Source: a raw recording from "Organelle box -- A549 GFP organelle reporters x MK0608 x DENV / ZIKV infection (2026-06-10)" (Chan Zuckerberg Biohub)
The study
Live A549 human lung adenocarcinoma cells carrying one GFP organelle marker and one mCherry virus reporter are imaged with or without dengue or Zika virus, and with MK-0608 (an inhibitor of viral genome replication) or its solvent DMSO.

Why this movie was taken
It is one of 9 fields of the uninfected, DMSO (vehicle) condition, well 012, a control to compare with Zika-infected and MK-0608-treated wells. Nobody chose it for what it shows. Top left: GFP-SEC61B, an endoplasmic reticulum marker. Top right: label-free phase, one plane. Bottom left: mCherry reporter pAL17, a Zika translocation sensor; from general knowledge, such sensors are anchored in the ER and move to the nucleus when cut by viral protease. Bottom right: merge, GFP green, mCherry magenta. Spinning-disk confocal, 0.352 µm per pixel. Only 4 frames, at 0, 6, 12 and 18 h after the first, so cells can move, divide or detach unseen. GFP is a maximum projection that may miss part of the cell depth; how mCherry was projected is not stated. Fluorescence is reduced in size, gamma 0.7, fixed contrast, and can saturate. Bleaching, drift and focus are uncorrected. Fields of one well may overlap.

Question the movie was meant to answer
Without virus or antiviral, how do the ER marker, the sensor and the cells look, and does anything change over 18 h?

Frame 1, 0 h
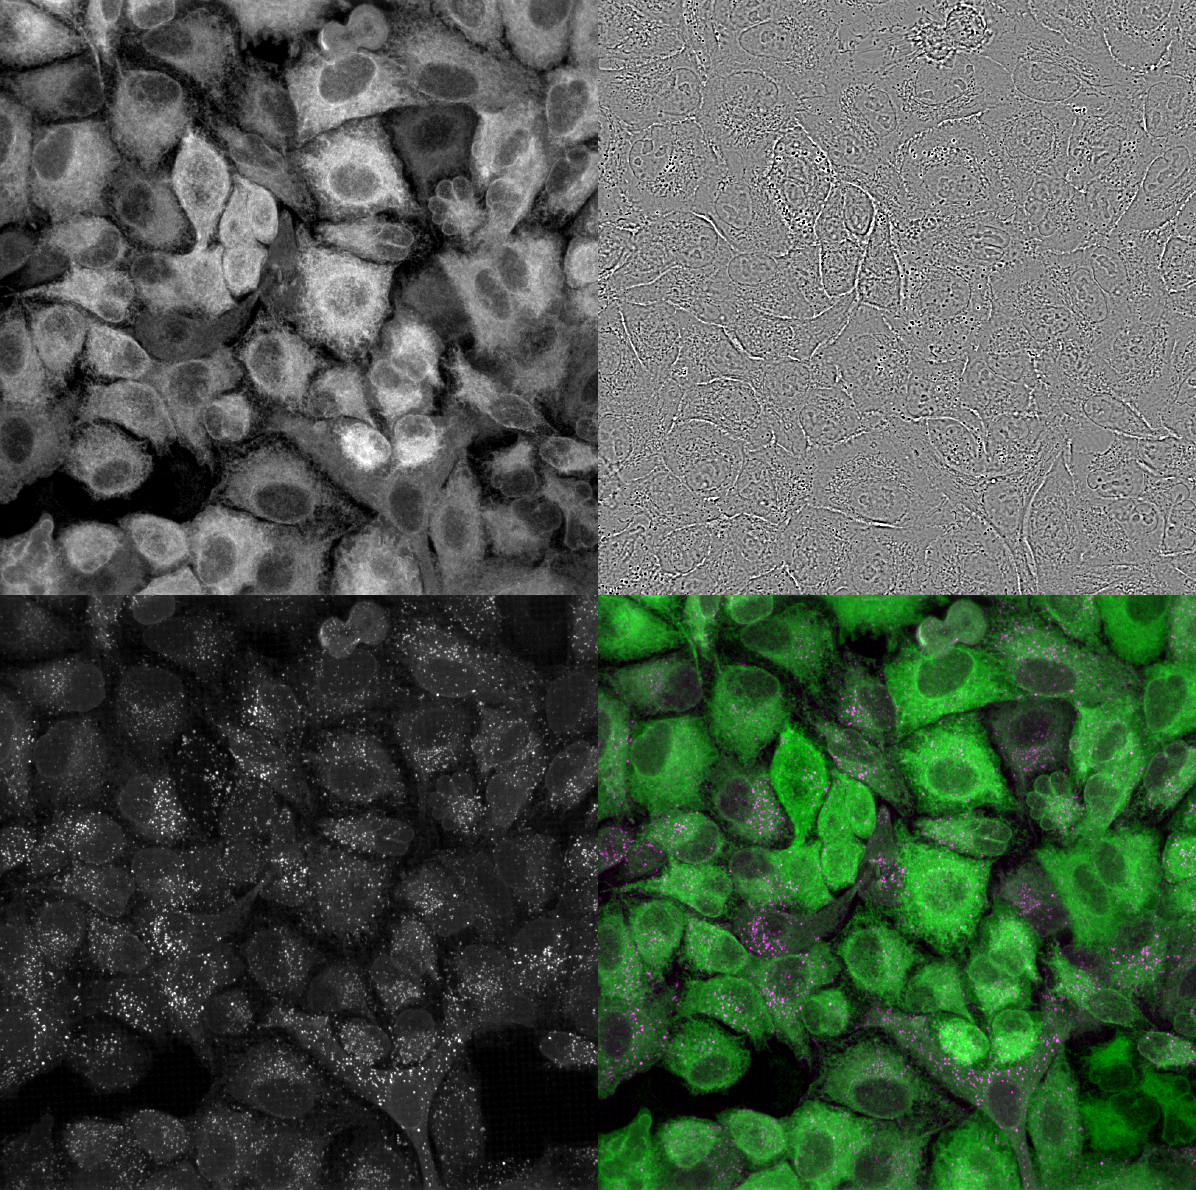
These A549 lung epithelial cells form a nearly confluent sheet, and each cell's ER is a continuous membrane network joined to the nuclear envelope. GFP-SEC61B, a subunit of the channel that passes new proteins into the ER, marks that network. Flaviviruses such as Zika remodel ER membranes to replicate their genomes, and their protease would cut the sensor and free mCherry to enter the nucleus. With neither virus nor drug here, the movie tests how ER, sensor and cells behave on their own.

At the start the ER looks unperturbed: it is dense around the nucleus, thins to a lacy periphery and outlines dark nuclei with a fine rim. SEC61B level varies widely between neighbours, and some cells lack a marker altogether. A lower-right patch of SEC61B-positive cells carries no detectable sensor, and the dark lower-left area, which looks empty in both markers, is full of textured cells in phase. Sampled nuclei hold diffuse mCherry at about 0.6 of the surrounding cytoplasm, so it is present but not enriched, as expected without protease. Much of the rest sits in cytoplasmic puncta. These are probably lysosomes, where mCherry is known to stay fluorescent [PMC3931630], or aggregates; autofluorescence is less likely, because cells without sensor show almost none.

Most cells are spread and attached. Several have multilobed nuclei, perhaps from faulty division. A rounded, granular pair at the top, joined at a waist, may be finishing division, dying or detaching. Compact bright pairs could be recent daughters.

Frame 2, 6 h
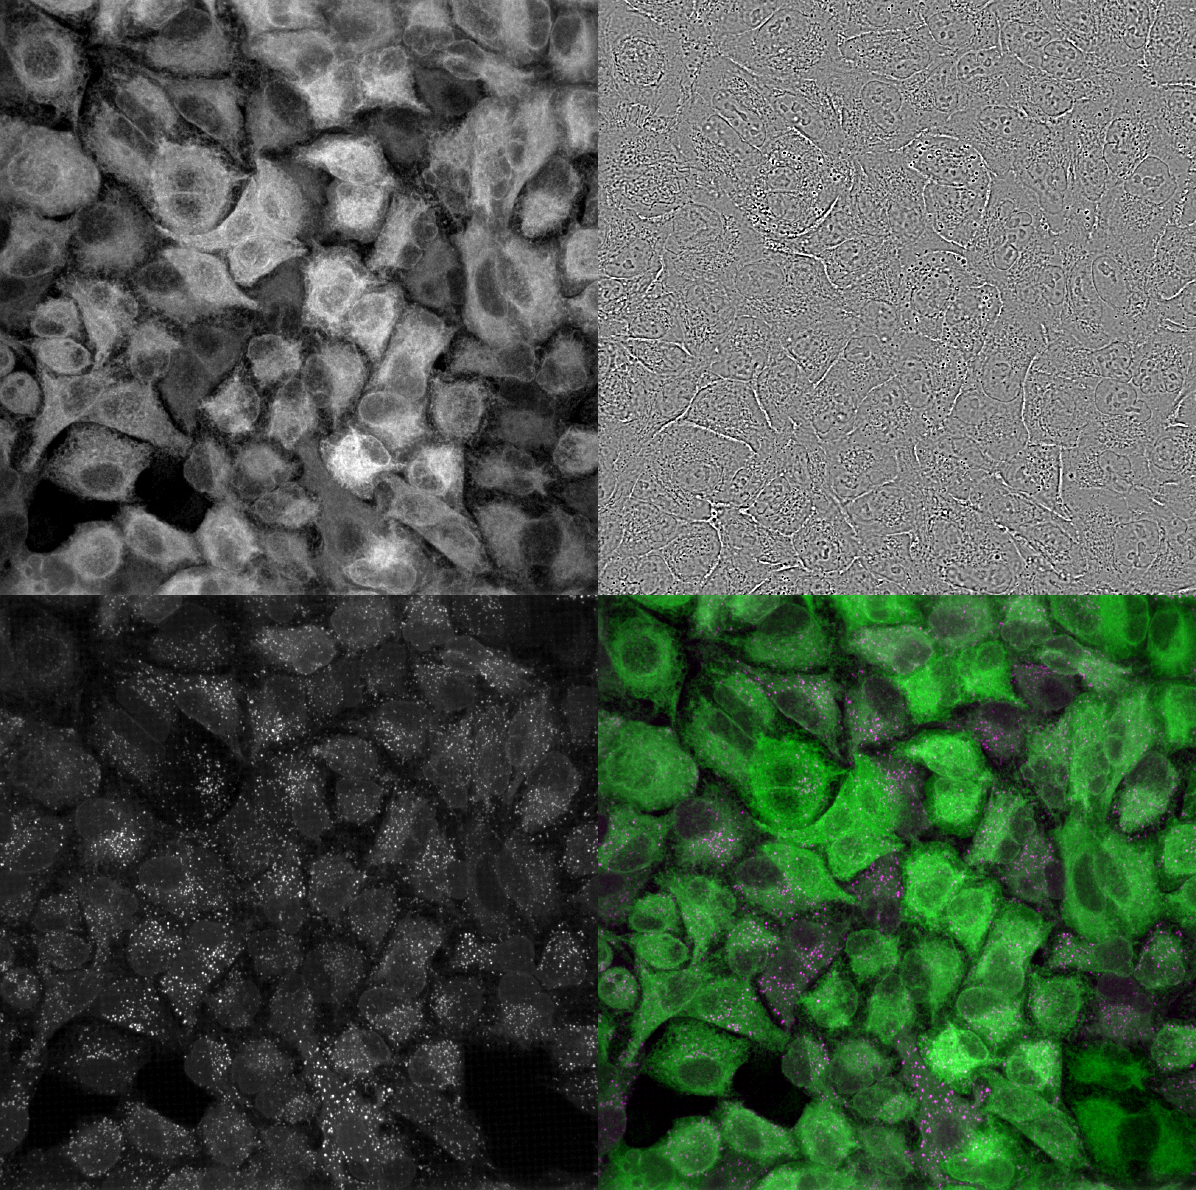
The sheet is renewing itself by cell division while its ER stays normal. Where two large SEC61B-rich cells lay near the centre at 0 h, each is now replaced by two smaller, abutting cells of similar brightness. Both members of each pair carry the dark phase granules of the cell that was there, which fits daughters sharing its contents, although mitosis itself fell between frames. A third large cell just above has probably divided too. SEC61B still forms dense perinuclear ER, a lacy edge and a fine nuclear rim in these and other spread cells.

The brightest compact pair from 0 h has flattened and become angular. The SEC61B-rich, sensor-poor spindle cell is now a broad cell with the same many granules and the same low diffuse mCherry, about a third of the field's median. Its nucleus shows two dark lobes divided by a thin SEC61B-positive line, either a deep fold or two nuclei pressed together. The rounded pair is gone, but two sensor-bright spread cells lie at its site, so it may have respread after division rather than died. Two small true gaps in the sheet have been covered or nearly so.

Sampled nuclei still hold less mCherry than the cytoplasm in most cells, and puncta persist, so they do not depend on infection. The sensor-negative patch at lower right still overlies SEC61B-positive cells and its edges follow their outlines. The lower-left dark area is likewise occupied by cells lacking both markers.

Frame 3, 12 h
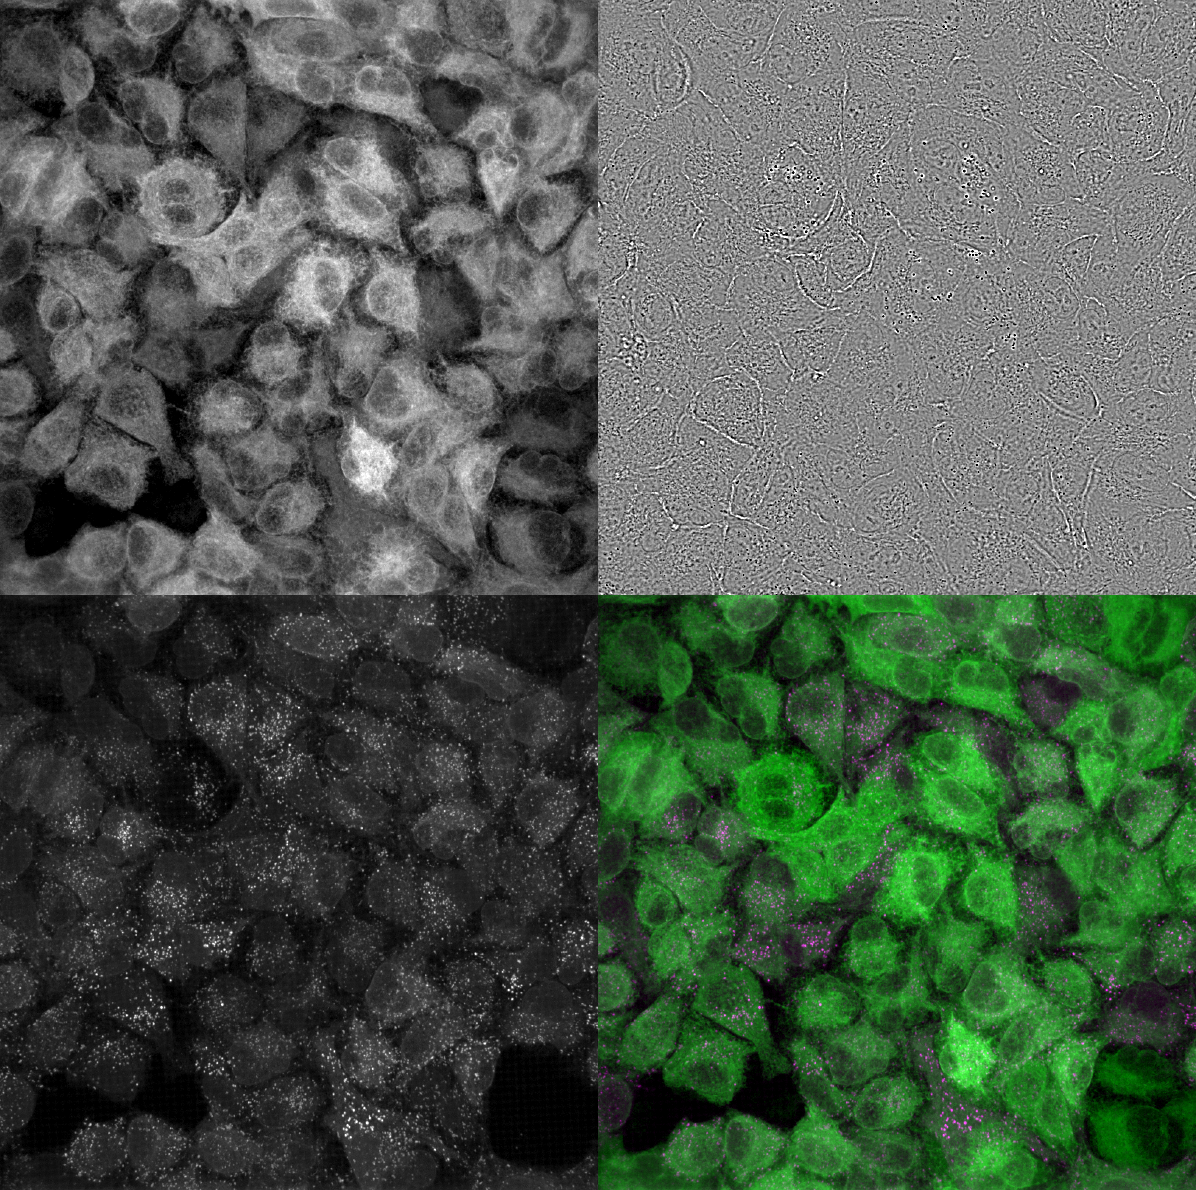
The sheet keeps remodelling by crawling and spreading, and its ER stays normal: SEC61B still marks dense perinuclear membrane, lacy edges and nuclear rims. The two bright central cells have moved apart, their nuclei going from roughly 13 to 21 µm between centres, and the pair above them has flattened to expose oval nuclei. Both pairs are behaving as daughters would after division. The cells lacking both markers at lower left remain in place, textured in phase between labelled neighbours. The broad granular cell keeps its two nuclear lobes and the thin SEC61B-positive line between them, so a deep envelope fold or two nuclei both remain possible and the arrangement is stable over hours.

Sampled nuclei still carry diffuse mCherry mostly below the cytoplasmic level, so the sensor shows no sign of release. The lower-right sensor-negative patch again outlines SEC61B-positive cells and has essentially no puncta, which fits puncta made from the sensor. The granular cell still has low diffuse mCherry yet keeps a cluster of puncta on the same side of its nucleus, as it did at 0 and 6 h. These may be old sensor held in lysosomes after expression fell, or that cell's own autofluorescence, since it is unusually granular.

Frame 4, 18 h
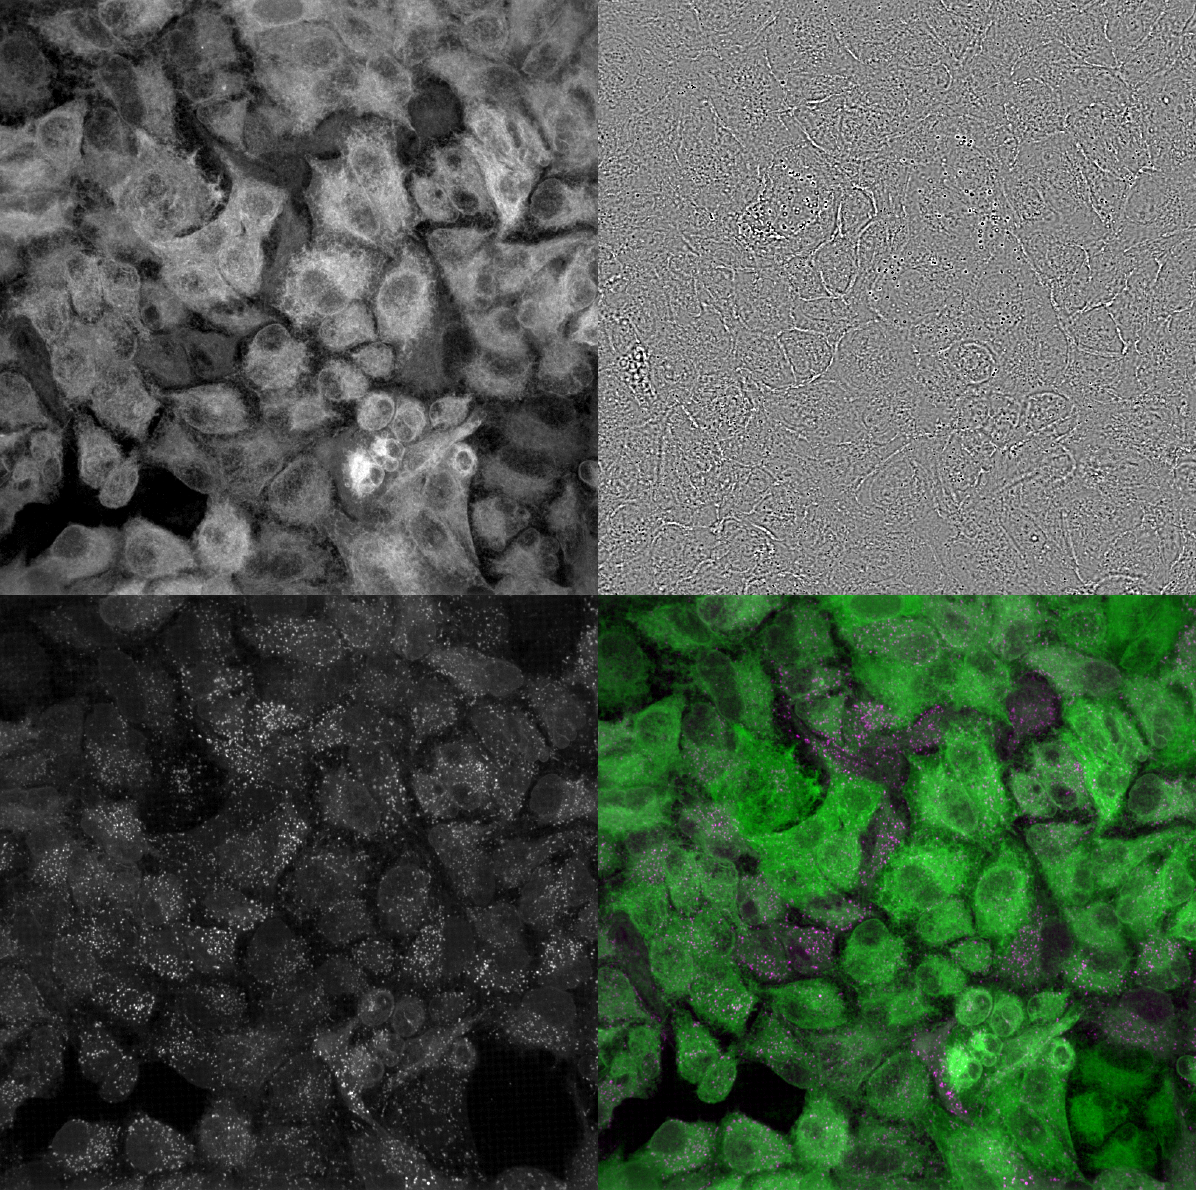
The main new event is local: where the most SEC61B-rich compact cell sat at 12 h, there are now two intensely labelled pieces bearing hollow bodies a few micrometres across, rimmed by SEC61B and the sensor, with several rounded cells about 12 µm wide beside them. That cell may be blebbing and fragmenting as it dies, or it may be alive and vacuolated. The rounded cells could be recent daughters or neighbours. Phase favours caution, because texture there is like the rest of the sheet and not coarse like the rounded pair seen at 0 h. With no virus or drug, this is background behaviour either way, and most neighbours remain spread.

Elsewhere the ER is still lacy with nuclear rims. The granular cell has spread, its two nuclear lobes no longer clearly resolved, so fold versus two nuclei stays open. Another site shows several dark holes in both SEC61B and sensor, either nuclear lobes or vacuoles; their sensor level matches that of a nearby nucleus, so the test does not separate them.

Sampled nuclei still hold less mCherry than the cytoplasm. Puncta are about as numerous as at 0 h, roughly 2,500 in the field, but the brighter ones have dimmed by about a quarter since then, from bleaching, focus or turnover. The sensor-negative patch at lower right persists, as do the cells lacking both markers at lower left. Over 18 h, then, cells move, probably divide and may occasionally die, while ER pattern and nuclear sensor show no sheet-wide shift.

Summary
These A549 cells form a nearly confluent, motile sheet. SEC61B, part of the ER's protein-import channel, marks a membrane network continuous with the nuclear envelope. The sensor is expected to keep its mCherry out of nuclei until viral protease cuts it. At 0 h the ER is dense around nuclei and lacy at the edges, SEC61B level varies between neighbours, several nuclei are multilobed, and much of the mCherry lies in cytoplasmic puncta. By 6 h at least two large SEC61B-rich cells have each been replaced by a pair of smaller cells sharing their granules, so they very probably divided between frames. A rounded pair has gone, with two spread, sensor-bright cells at its site. A granular cell shows two nuclear lobes at 6 and 12 h, no longer clearly resolved at 18 h. By 18 h the most SEC61B-rich cell's site holds bright pieces with small rimmed bodies, from its death or from vacuolation. Through all this, most cells stay spread and their ER looks normal. An apparent lower-left gap is occupied throughout by cells lacking both markers.

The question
The movie answers it for this field. All four frames show lacy ER with nuclear rims, uneven SEC61B, and a sensor that is partly punctate. In sampled nuclei diffuse mCherry has a median of 0.6 to 0.8 of the nearby cytoplasm at every time, a low baseline with no upward trend; by contrast, in one Zika-infected field of the same series, selected nuclei reach about six times the cytoplasm by 18 h. Puncta stay near 2,500 but the brighter ones dim by about a quarter. Sister uninfected fields and that infected field dim too, so this need not mean biology. Puncta, multilobed nuclei and cells missing a marker therefore cannot by themselves be credited to Zika or MK-0608. Six-hour gaps hide divisions and deaths, and one field cannot give rates.

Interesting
1. Two kinds of cell escape the reporters: a lower-right patch has SEC61B but no sensor, and lower-left cells have neither. The first would hide infection from the sensor, and the second would be counted as bare space in fluorescence. I am confident of both, since phase shows cell texture at lower left in every frame. They could be clones that lost or silenced the constructs. Segment cells from phase or a nuclear dye, genotype sorted cells, and infect them with viral antigen staining.

2. mCherry puncta persist without virus but are almost absent from cells without sensor, so most probably come from the sensor, in lysosomes or aggregates. The exception is the granular cell, which has little diffuse sensor and many puncta, perhaps old lysosomal mCherry or autofluorescence. Image parental cells without the sensor, and add LAMP1 staining and lysosomal inhibitors.

3. The most SEC61B-rich site holds the strongest signal in all four frames, probably one cell, and it is where bright pieces with rimmed bodies appear at 18 h. It was spread and angular at 6 and 12 h, so rounding alone does not explain its brightness. High expression might stress the ER, but one case makes this weak and death is not certain. Track many cells at 10-minute intervals, relating early SEC61B level to caspase activation and ER-stress reporters.

